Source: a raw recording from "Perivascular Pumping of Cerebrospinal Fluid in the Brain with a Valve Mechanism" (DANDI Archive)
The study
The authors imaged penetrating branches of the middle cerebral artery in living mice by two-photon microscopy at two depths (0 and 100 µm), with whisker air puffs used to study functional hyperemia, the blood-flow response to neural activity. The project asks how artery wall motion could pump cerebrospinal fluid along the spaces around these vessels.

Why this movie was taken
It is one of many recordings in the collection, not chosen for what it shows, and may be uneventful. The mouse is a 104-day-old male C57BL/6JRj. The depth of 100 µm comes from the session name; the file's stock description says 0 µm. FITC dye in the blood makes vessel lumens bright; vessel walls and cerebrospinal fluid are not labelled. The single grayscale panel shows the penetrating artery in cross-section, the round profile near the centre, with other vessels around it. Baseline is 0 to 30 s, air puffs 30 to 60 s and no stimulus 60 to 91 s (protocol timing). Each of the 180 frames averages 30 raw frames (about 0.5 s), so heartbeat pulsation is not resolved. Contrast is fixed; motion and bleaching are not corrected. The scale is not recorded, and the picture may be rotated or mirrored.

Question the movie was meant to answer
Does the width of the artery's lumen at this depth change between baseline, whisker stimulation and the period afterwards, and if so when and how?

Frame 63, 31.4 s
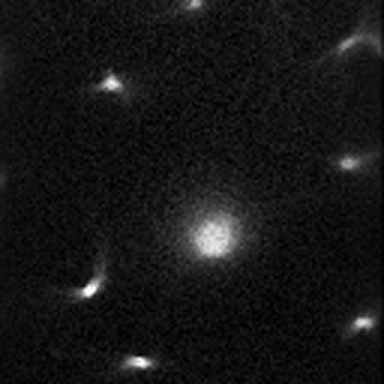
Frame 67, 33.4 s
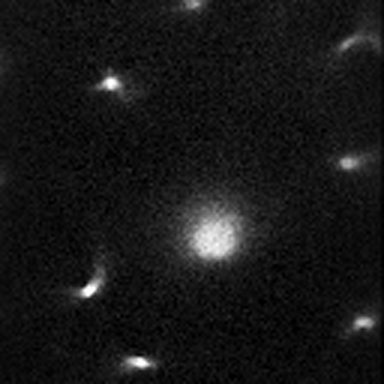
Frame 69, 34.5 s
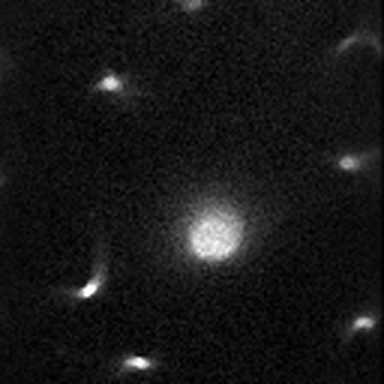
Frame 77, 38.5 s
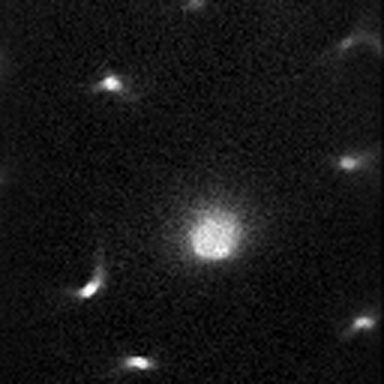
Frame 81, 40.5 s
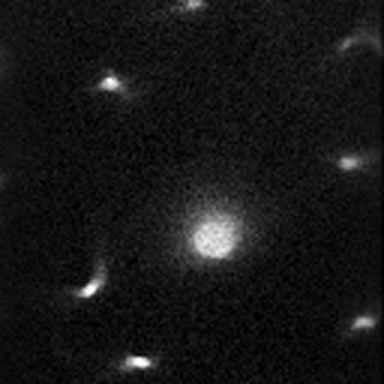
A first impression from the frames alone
Two separate full dilations during one scheduled 30 s puff train, with a complete return to resting width between them. Seen: the plasma core widens by about a quarter from about 32.4 s and is back at rest by about 44.5 s. It holds rest for about ten seconds, then widens by the same amount from about 55 s, while puffs are scheduled from 30 to 60 s. Established: sustained sensory stimulation usually gives an early peak followed by a lower plateau or a slow later component, while locomotion, whisking and arousal also dilate cortical arterioles. Inference: neuronal adaptation alone explains the first decline but not a full, abrupt second response. Renewed whisking or arousal, an interrupted puff train, or a dilator pathway that fires again after recovery are all possible. My notes on another recording, apparently of the same artery, also report two peaks, which makes pure chance less likely.

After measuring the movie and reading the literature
Brain artery widens twice during one whisker stimulation
During one scheduled 30-second run of air puffs to a mouse's whiskers, a brain artery widened by about a quarter, returned to its resting width for about nine seconds, and widened just as much again; the cause is untested, and a late second response to long whisker stimulation is already known.

What decides the cause is missing: puff triggers, whisker or pupil video, wakefulness and sham trials. What follows is what the vessel did.

Seen: during one scheduled 30 s puff run, a penetrating cortical artery widened twice. It opened about 2 s after nominal puff start, reached 1.23 times rest at 34.8 s, closed, stayed at resting width for about 8.5 s (0.983 against 0.991 before), and reopened from 53.9 s to 1.24, outlasting the scheduled puff end. Several thresholds and summed fluorescence agree, and both image axes widen. Drift, saturation and background changes do not explain it. Averaging 30 raw frames cannot create such a gap, though it hides heartbeat and brief jolts.

Repeats: separate peaks with return to or near rest appear in 3 of 6 recordings, from 2 of 3 mice, all at 100 µm. In 567 the return stops about 2% above rest. Recording 560 redilates without returning (trough 1.075). Neither 0 µm recording shows the pattern: 568 has only a small late rise, and 604's main late event begins at puff end.

First onsets in mouse 309 at 100 µm agree at about 32 s, but second onsets differ by 3.5 s. This speaks against a fixed two-train programme, not against irregular delivery. Large repeat events fell inside stimulation in 4 of 5 cases (p=0.030). This corrects an earlier count of 5 of 6, which included a late first response. It is fragile: 3 of 4 without 560 (p=0.085), 5 of 9 with smaller events (p=0.097), and chosen after seeing the data. Small dilations outside stimulation reach 1.06-1.08 in mouse 309. A spontaneous event therefore remains possible, at about 0.20.

Inferred: a late component of hyperaemia or renewed arousal/whisking, together about 0.67. The movement proxy gave no positive evidence for locomotion and cannot see whisking.

Nearest known: PMC9780254 describes a bimodal penetrating-arteriole response to 30 s puffs in awake mice, with smooth-muscle calcium dips at about 2.5 s and 20-30 s, and reports running at puff onset and offset. Its average diameter rises late rather than resting between peaks. I tested whether averaging jittered trials removes the gap; averages of these recordings keep it, so that explanation of the difference is not supported. Anaesthesia, depth or trial choice could differ.

Verdict: the observation is confirmed. The first reader's alternatives are reasonable and adaptation alone is insufficient, but refiring of a dilator pathway is not shown. The single-trial gap is a new case of a known kind. The source paper was unavailable, so it may already plot this.

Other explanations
1. Spontaneous dilation that happened to fall in the puff period: about 0.20. For: onset jitter, bumps outside stimulation up to 1.06-1.08 in mouse 309, fragile statistics. Against: no spontaneous event of 1.2 in the mouse-309 movies, and redilation in 4 of 4 at 100 µm. Not excluded.
2. Interrupted, hand-delivered or two-train puffs: about 0.10. No trigger log. Against a common fixed programme: within mouse 309 first onsets agree (31.8-32.3 s) while second onsets differ by 3.5 s (50.4 against 53.9 s). Variable delivery remains possible.
3. Imaging artefact: about 0.03. Against: isotropic change, return to the same size, small drift, constant background, several thresholds. Small focus changes are not directly tested.
4. Neuronal adaptation alone: can explain the first decline, not the second full peak; it would need recovery, dishabituation or another trigger.

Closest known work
PMC9780254 (opened): nearest. Same: two-photon penetrating arterioles, 30 s whisker puffs, early peak within 5 s plus a later phase; smooth-muscle calcium falls at about 2.5 s and again between 20 and 30 s. Second diameter peaks here come 23-27 s after nominal puff start in the three two-peak movies. It also notes earlier awake work with bimodal pial responses, and running at puff onset and offset. Differs: its average diameter progressively increases late; here single trials return to or near rest between similar peaks. Under NMDA block its diameter returned to baseline after the first peak without a late phase. Left as new: only the rest-level gap and abrupt second peak in single trials.
PMC8802326 (opened): movement and arousal drive large vascular signals; no two-peak puff response found.
PMC12567072 (opened) and PMC10336390 (opened; search terms had no match): valve modelling, no such trace found.
PMC13138759 and PMC7758506 (not opened): abstracts only. PMC3100929: unavailable, nothing claimed.

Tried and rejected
Enrichment in checks: counted 560's first response (34.4 s) as a repeat; corrected in a check, weaker result reported.
Averaging test: I had supposed that averaging trials with jittered second onsets could turn them into a smooth late rise as published. Averages of two, three, four or all six recordings still dip to about 0.99-1.02 between peaks, so this was not supported and is withdrawn.
Movement proxy: frame difference outside the artery shows no excess at onsets, but injected 3-px jolts were weak in 560 (z=2.0) and 604 (z=3.5), so it is insensitive there and cannot see whisking anywhere. A check's onset increase included the artery and was not used.
Contours: half-maximum unstable in 604 (8% saturated core), and the 0.6 contour fails in 603; fixed contours used as a check.
Depth as an on/off factor: not adopted, only one 0 µm recording in each of two mice.

